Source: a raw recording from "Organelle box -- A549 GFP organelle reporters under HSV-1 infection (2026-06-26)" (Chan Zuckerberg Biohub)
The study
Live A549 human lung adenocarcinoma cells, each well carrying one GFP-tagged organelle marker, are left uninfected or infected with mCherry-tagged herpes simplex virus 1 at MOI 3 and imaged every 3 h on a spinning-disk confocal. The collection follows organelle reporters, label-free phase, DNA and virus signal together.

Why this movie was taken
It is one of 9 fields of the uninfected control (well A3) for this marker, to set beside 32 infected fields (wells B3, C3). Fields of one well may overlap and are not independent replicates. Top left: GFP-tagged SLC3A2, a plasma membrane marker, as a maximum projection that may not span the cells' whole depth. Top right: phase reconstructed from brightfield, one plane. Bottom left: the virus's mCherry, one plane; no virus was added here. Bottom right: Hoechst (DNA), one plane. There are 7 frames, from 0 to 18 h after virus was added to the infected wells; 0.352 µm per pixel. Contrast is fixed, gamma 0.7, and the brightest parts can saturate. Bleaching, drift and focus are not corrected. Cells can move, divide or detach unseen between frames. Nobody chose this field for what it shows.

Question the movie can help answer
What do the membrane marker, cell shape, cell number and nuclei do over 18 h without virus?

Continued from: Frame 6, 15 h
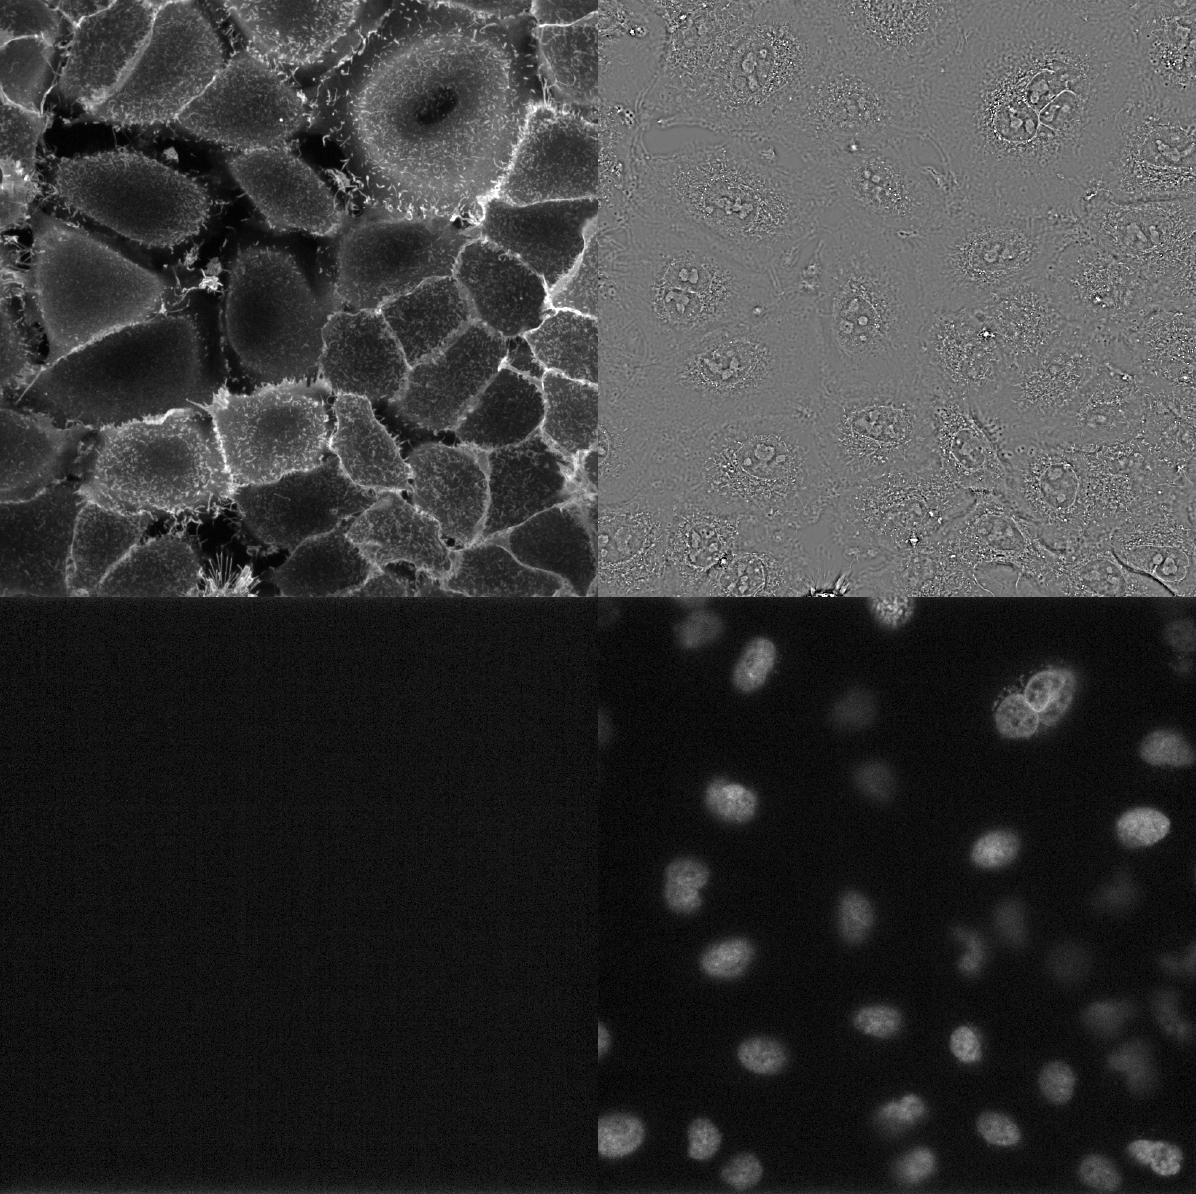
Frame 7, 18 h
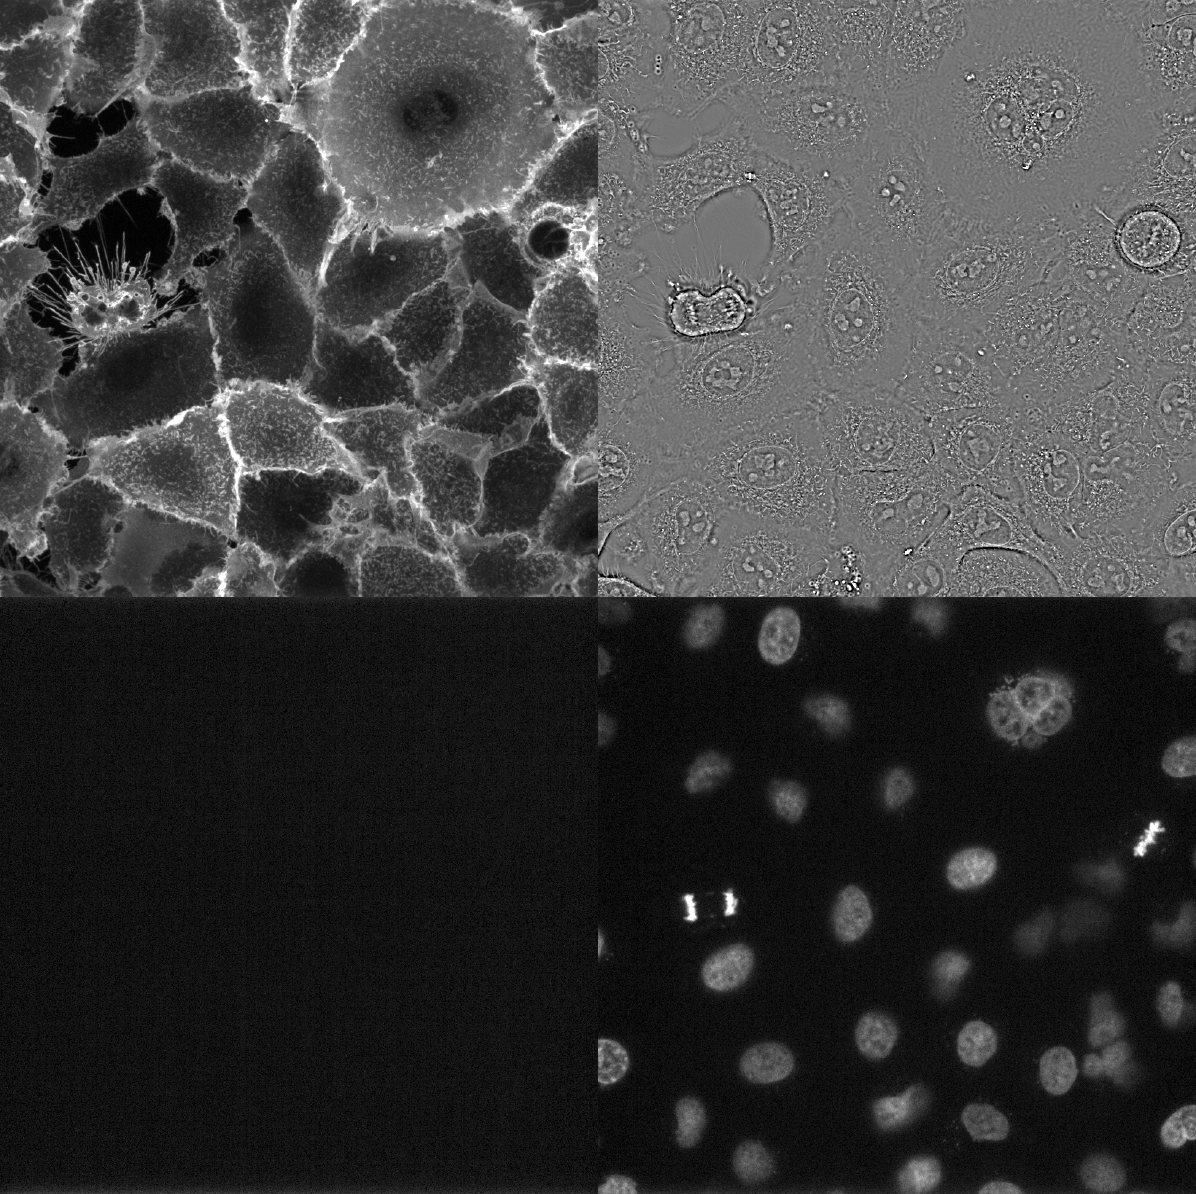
The uninfected population is still cycling at 18 h: two cells are caught in mitosis and two more have apparently divided since 15 h. At left, the large cell whose nucleus looked indented at 15 h is in anaphase: two parallel chromatin bars lie about 14 µm apart along an elongated cell with a waist, probably an early cleavage furrow. The cell just above it has given way to two smaller cells with small nuclei, and the prophase-like cell at the top edge to two cells sharing a new SLC3A2-lined border. At right, another rounded cell has a tight metaphase-like bar; its dark centre means the projection misses its upper part.

The anaphase cell's SLC3A2-rich retraction fibres span a patch of bare substrate of roughly 500 µm², edged by the two small new cells. A real gap has opened there, probably because one cell rounded while its neighbour's daughters had not yet respread.

Elsewhere, SLC3A2 outlines nearly continuous contacts among the left-hand cells, supporting the view that most spaces there at 15 h were unsampled low margins.

The giant cell remains spread, with clustered nuclear lobes and puncta. Nuclei now number about thirty whole ones, or just over forty with those cut by the edges, about 1.5 to 1.7 times the start counted the same way, though some may have migrated in. mCherry stays empty, so rounding here needs no virus.

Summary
These uninfected A549 cells grew from a loose sheet with about a quarter of the field bare at 0 h to a nearly confluent one, with 1–2% bare at 15–18 h, through division, spreading and probably some immigration. SLC3A2, which from other work links amino-acid uptake to integrin adhesion (PMC10562705), marked the surface, microvilli and contacts throughout.

Dividing cells rounded while retaining SLC3A2-rich retraction fibres, then respread and rebuilt borders. Two round daughters at 6 h had flattened by 9 h, when a neighbour had apparently divided and an upper-left cell had a metaphase-like chromatin bar. That cell and a lower-right one had apparently divided by 12 h, followed by probably five more by 15 h, when another was in apparent prophase. By 18 h that cell and one at left had apparently divided, one cell was in anaphase and another probably in metaphase.

A giant multinucleated cell probably entered mitosis by 3 h, returned undivided to interphase by 6 h, and survived to 18 h. Divisions and migrations between frames were inferred from before-and-after arrangements, so individual lineages are uncertain.

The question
Partly answered. SLC3A2 stayed at the surface, and its contact network became more continuous (0, 6 and 18 h). Cells spread and packed together, with transient rounding at mitosis (3, 6, 9 and 18 h). Whole nuclei rose from about 20 to 30, or from 26 to just over 40 with those cut by the edges: 1.5- to 1.7-fold rather than a doubling, and immigration blurs the division rate. Most interphase nuclei remained ovals, smaller after division; a few were indented or lobed from 6 h, and some looked dim at 15–18 h, when crowding and the single focal plane complicate reading them. No clear death was seen, and mCherry stayed empty. SLC3A2 abundance and cell area cannot be judged reliably because the sampled depth varied. This is one field, so it cannot establish the well's typical behaviour or an infection effect.

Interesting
1. The giant cell failed division yet persisted, with nuclear lobes and one small nucleus-like body at 18 h that may be a micronucleus. The finer Hoechst puncta were there at 0 h and occur in other cells, so they are probably mitochondrial DNA. Undivided exit is fairly sure, its mechanism unknown; in other tumour cells, giant cells enter mitosis and leave it multinucleated (PMC9957731). Minute-scale imaging of tubulin, centrosomes and lamin would separate a multipolar spindle from checkpoint slippage.

2. Two neighbouring lower-left cells keep SLC3A2 about two to four times brighter than adjacent cells, with denser microvilli, apparently from 0 to 18 h. This could reflect stable expression differences or height; persistence is moderately sure, the cause is not. Full-depth stacks, surface SLC3A2 antibody and sorting by GFP level followed by amino-acid uptake assays would distinguish these.

3. SLC3A2-rich fibres span bare substrate around the anaphase cell at 18 h. They may anchor the cell and guide respreading, as in other cells (PMC7614879); their presence is clear, that role here a guess. Imaging active β1-integrin, then cutting fibres by laser or deleting SLC3A2, would test it.

